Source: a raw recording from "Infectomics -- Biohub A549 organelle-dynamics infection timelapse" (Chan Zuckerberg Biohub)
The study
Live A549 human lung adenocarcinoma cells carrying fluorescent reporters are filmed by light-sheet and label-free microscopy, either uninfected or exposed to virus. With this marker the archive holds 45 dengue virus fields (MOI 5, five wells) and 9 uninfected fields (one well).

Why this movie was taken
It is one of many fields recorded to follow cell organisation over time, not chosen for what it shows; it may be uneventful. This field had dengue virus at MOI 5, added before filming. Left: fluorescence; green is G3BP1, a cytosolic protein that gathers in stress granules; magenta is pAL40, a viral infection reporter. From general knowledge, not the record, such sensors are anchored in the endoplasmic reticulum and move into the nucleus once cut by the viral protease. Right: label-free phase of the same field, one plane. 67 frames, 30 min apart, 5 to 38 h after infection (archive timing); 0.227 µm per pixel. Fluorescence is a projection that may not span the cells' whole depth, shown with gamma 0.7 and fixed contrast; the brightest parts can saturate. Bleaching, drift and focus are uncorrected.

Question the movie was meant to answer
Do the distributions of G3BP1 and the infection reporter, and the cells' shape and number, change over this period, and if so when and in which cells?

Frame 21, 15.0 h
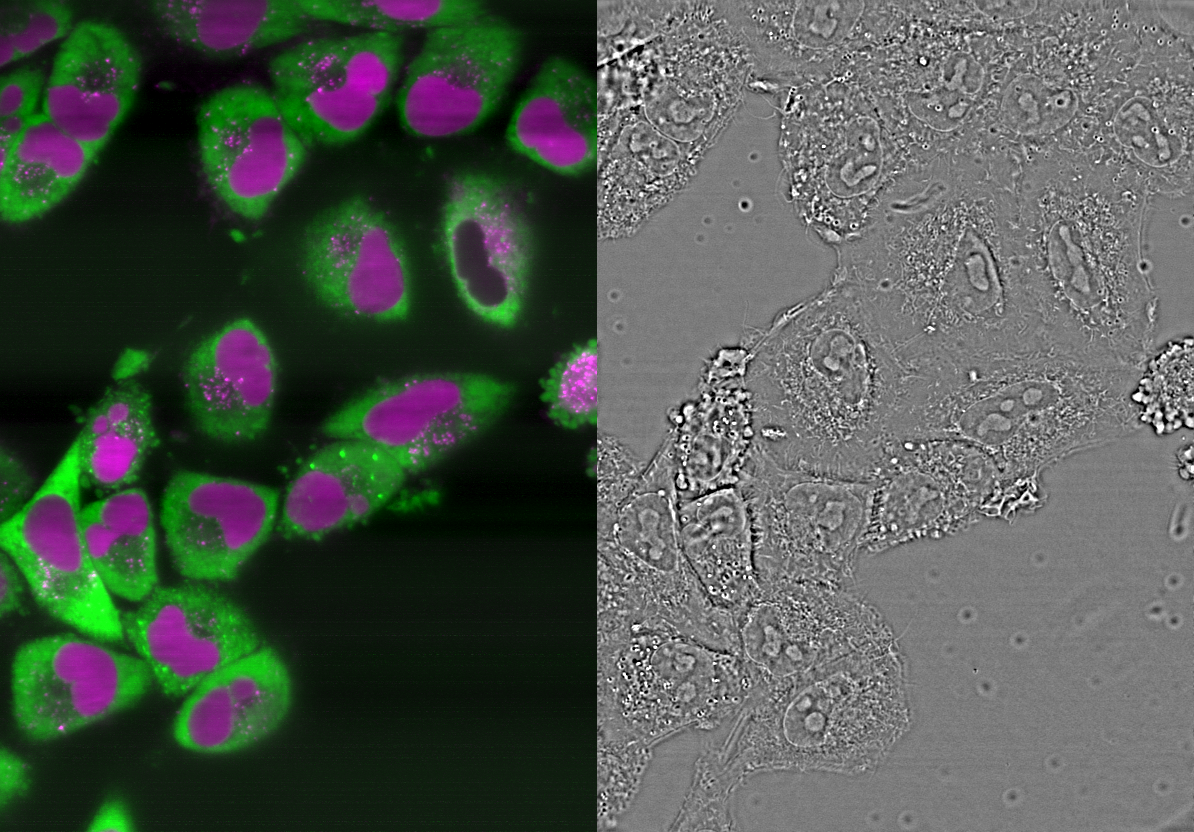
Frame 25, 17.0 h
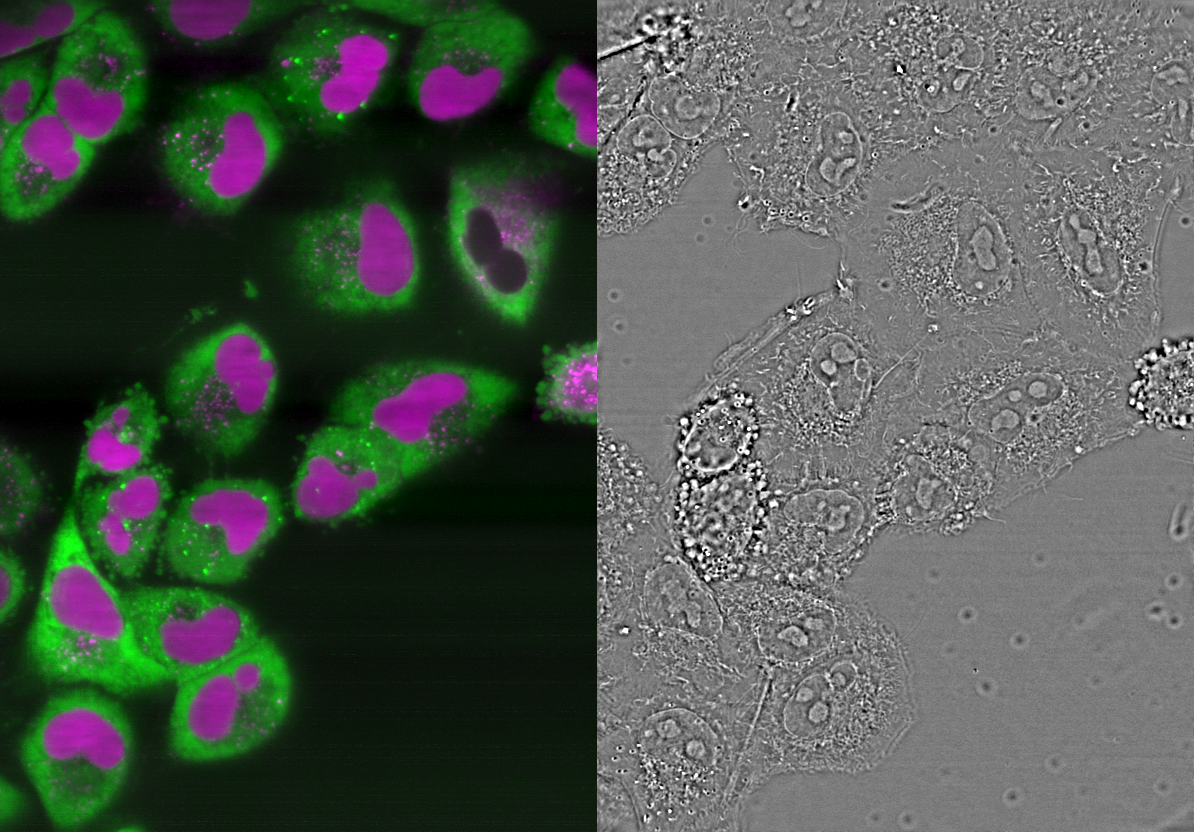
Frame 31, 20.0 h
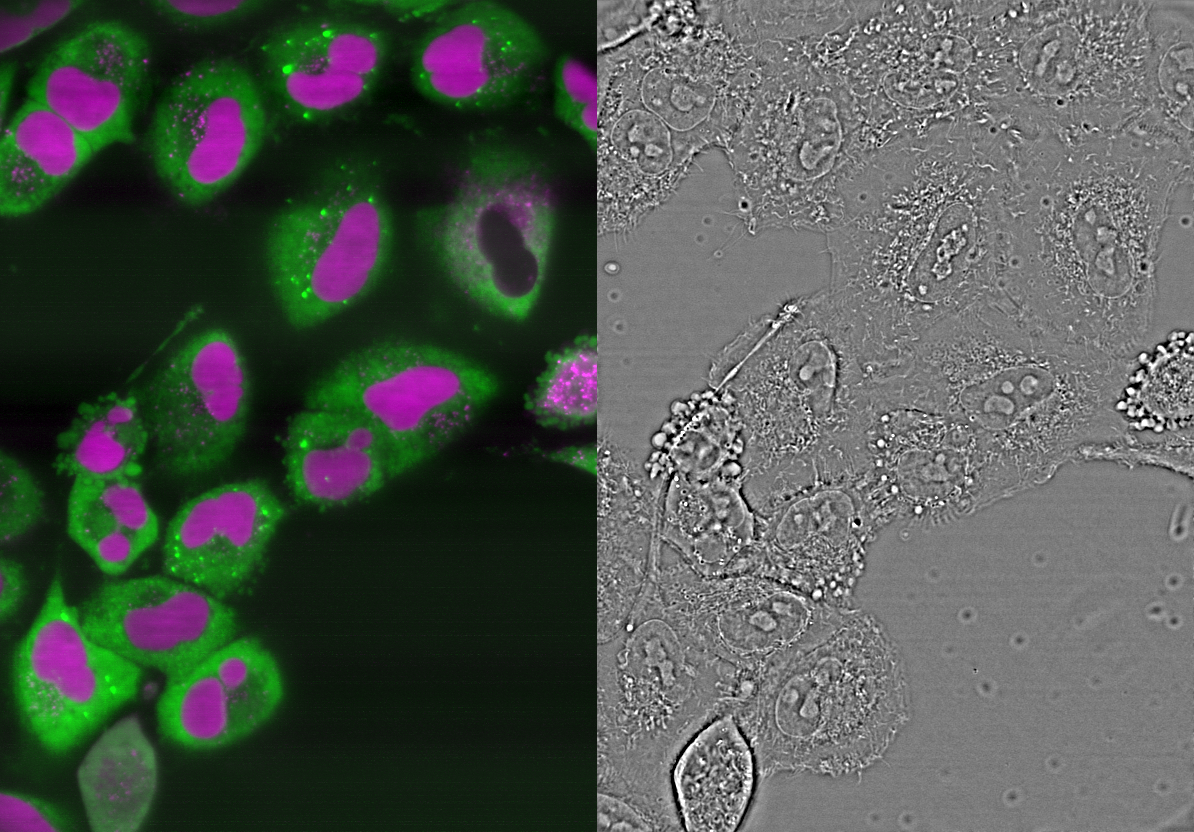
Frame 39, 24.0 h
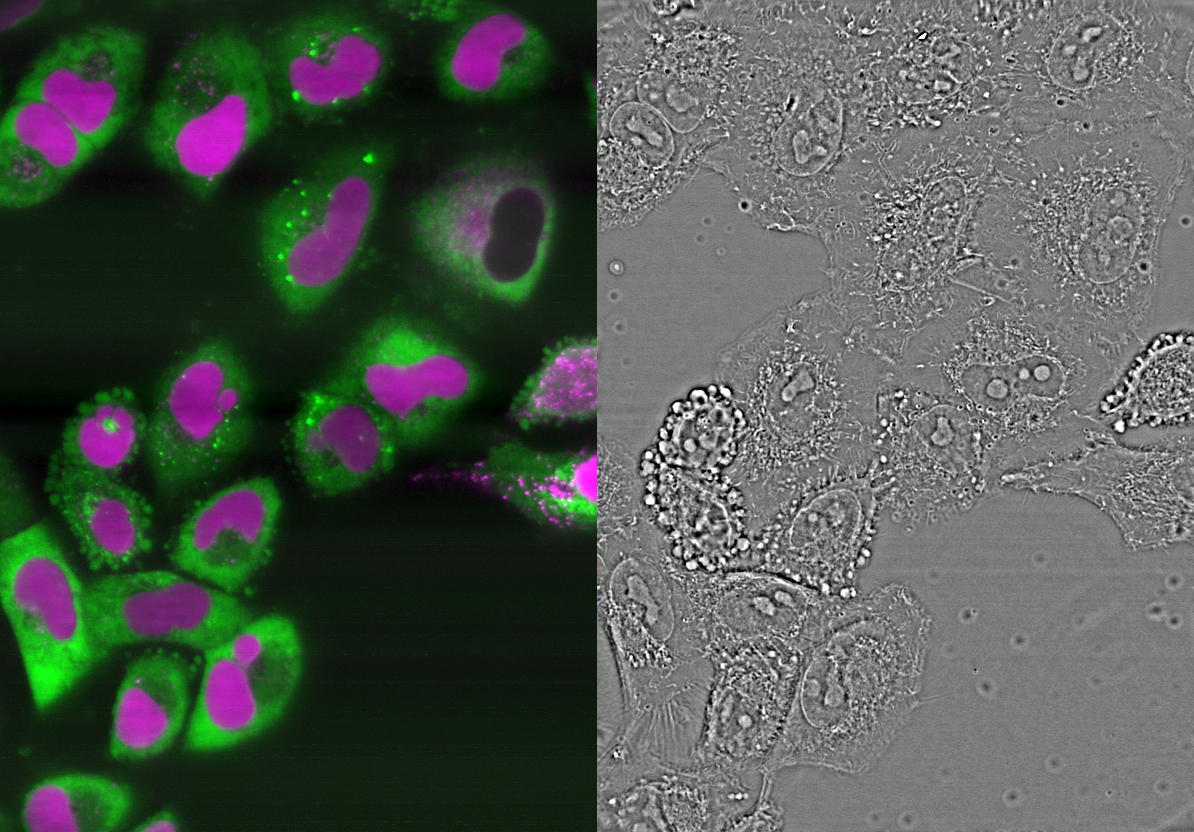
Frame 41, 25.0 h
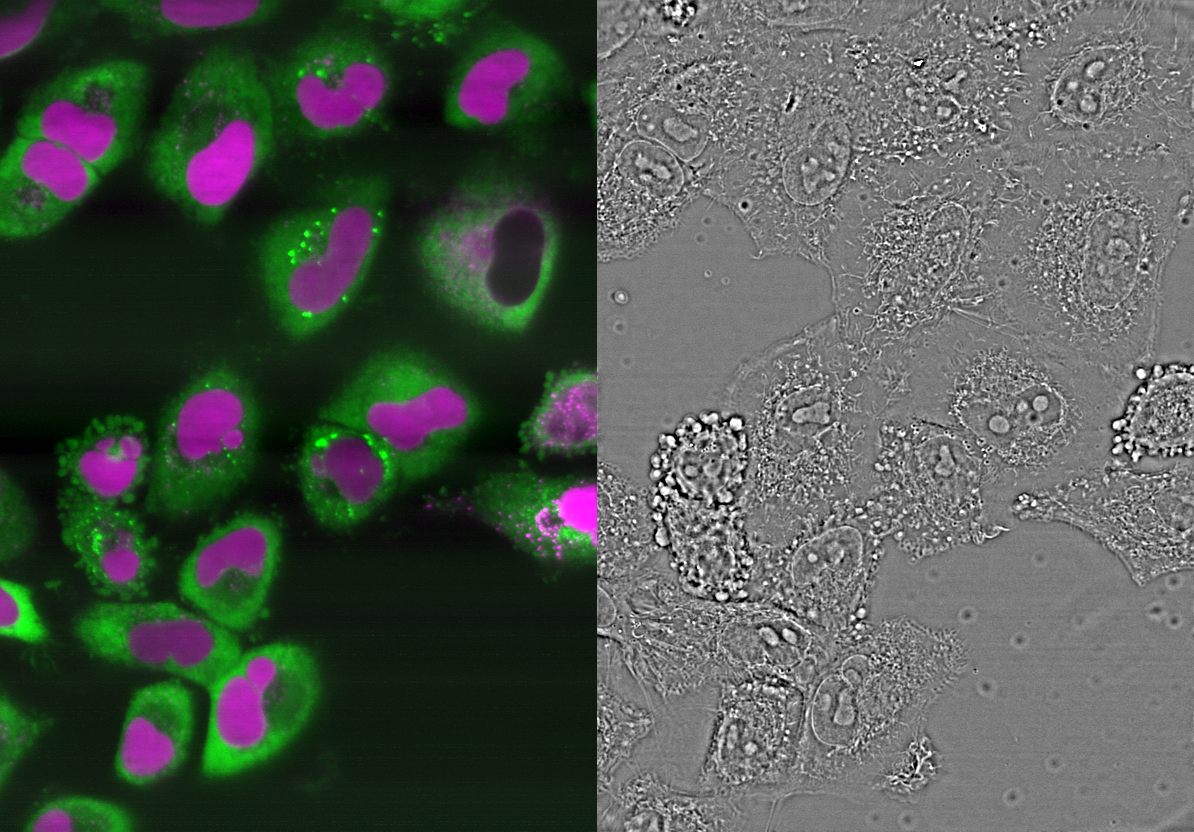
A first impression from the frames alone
G3BP1 condensation cycles in single cells, and sisters follow different schedules. Seen: the kidney-nucleus cell fills with granules by 16.5 h, is nearly smooth by 18 to 19 h, refills at 20 h and clears by 21.5 h. Its sister starts about two hours earlier and keeps granules far longer. Established: hepatitis C infection can make stress granules oscillate through PKR and GADD34, while dengue has been reported to suppress granules. Inference: here suppression seems leaky or intermittent and set by each cell rather than by lineage or field.

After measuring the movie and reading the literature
Stress granules come and go after dengue infection
In one dengue-infected lung cell the protein G3BP1 gathered into bright dots twice with a two-hour pause between, while its sister cell started two hours earlier and kept dots, with dips, for about twelve hours.

What could not be tested comes first. Nothing here reports translation, eIF2-alpha, PKR or GADD34, and per-cell granule timing was not measured in uninfected cells. The mechanism in the first reader's note is therefore untested.

What is seen is good. A cell dividing at the start of the film gives two daughters that stay side by side. Both move the infection reporter into the nucleus, with similar levels at 14.5 h (0.28 and 0.26). The right daughter forms G3BP1 bodies at 14.5 h and, with dips, keeps them until about 26.5-27 h. The left one, with the kidney-shaped nucleus, fills with bodies at 16.5 h, is smooth from 18 to 19.5 h, refills at 20 h and is clear from 21 h. The first reader's timing is right. It is two pulses in one cell, not an established cycle.

Optics are an unlikely cause. Sharpness of the reporter at the nuclear rim and cytosolic brightness barely change between on and off frames. Green-rim sharpness does vary and is highest in two on-frames, though bodies on the rim raise it and the ranges overlap. The archive's projection may miss part of the cell, so movement out of the slab is improbable but not excluded; 'off' means below detection in a reduced 8-bit projection sampled every 30 min. Other cells do not switch in step, and blebbing does not track granules.

Intermittency is not confined to this cell: an automated rule finds it in 15 of 48 granule-positive tracks in three dengue wells, and not in 33. That count is unvalidated, and the three cases viewed in other wells are each blemished. Two uninfected fields, from a single well, have several-fold fewer bodies.

Stress granules assembling and dissolving is the best reading; another G3BP1 condensate is possible. That lineage does not matter is not shown: one pair cannot show it, and the adjacent pair switches on about 1 h apart.

The phenomenon has a precedent. Roth and colleagues write that dengue infection of Huh7 cells 'induced few sporadically oscillating SGs', citing Ruggieri 2012; that primary paper was closed to me. What remains is the A549 setting and one followed sister pair.

A possible link between granules and falling nuclear reporter is weak across cells and is contradicted within the pair: the reporter rose during the first granule hours of both sisters, and the left cell's later fell mostly without granules.

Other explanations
1) Focus or depth: the projection may not span the cell, so bodies could leave the imaged slab. About 7%: all go at once, twice, while reporter-rim sharpness is unchanged; green-rim sharpness does vary, and without the raw stack this is not fully excluded. 2) Blebs counted as bodies: about 3% for K, whose bodies lie inside the cytoplasm; more likely in the automated population counts. Bleb roughness against granule load: median rho -0.01, 30 of 61 tracks positive. 3) Reporter puncta in the green channel: under 3%. 4) RNase L-dependent bodies or another G3BP1 condensate: about 20%; described for adenovirus mutants (PMC13426940, abstract only). 5) Tagged-G3BP1 or imaging-stress artefact: about 8%; uninfected cells with the same tag seldom show bodies, but from one well. 6) For the sister claim, ordinary variation between any two infected cells: the default, not excluded.

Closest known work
Nearest opened: PMC5225315 (Roth 2017, mBio; passages read), which says 'we found previously that infection of Huh7 cells with DENV induced few sporadically oscillating SGs', citing Ruggieri 2012. Same virus and same intermittent granules. Differs: Huh7, not A549; their own fixed eIF3B staining found no granules in DENV-infected cells and reduced arsenite-induced ones. Left as new: A549 cells with live G3BP1, and one followed sister pair. PMC3873964 (Ruggieri 2012; tried, not in the open collection): primary source; its DENV data and any sister comparison unchecked. PMC4996823 (review; passages read): HCV oscillation in interferon-treated Huh7 and GADD34. PMC3509664 (review; passages read): PKR and granules in HCV. PMC13497286 (passages read): live G3BP1 with MHV and SFV, averages per cell, granules form then dissolve. PMC6613768 (Zika; abstract only): flavivirus limits granules. PMC8976915 (abstract only): granule-like bodies in bystander cells.

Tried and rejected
Blebbing coupled to granule pulses, suggested by eye: not supported (median rho -0.01). Field-wide synchrony: none. Focus shift: not by the reporter rim; green rim equivocal. First spot counter picked up blebs and neighbours' bodies and was replaced. A parallel batch job returned nothing and was redone. Fall of cytosolic G3BP1 with granules: no consistent link across cells. Reporter fall as a sign of translational pause: weak across cells, contradicted within the pair.

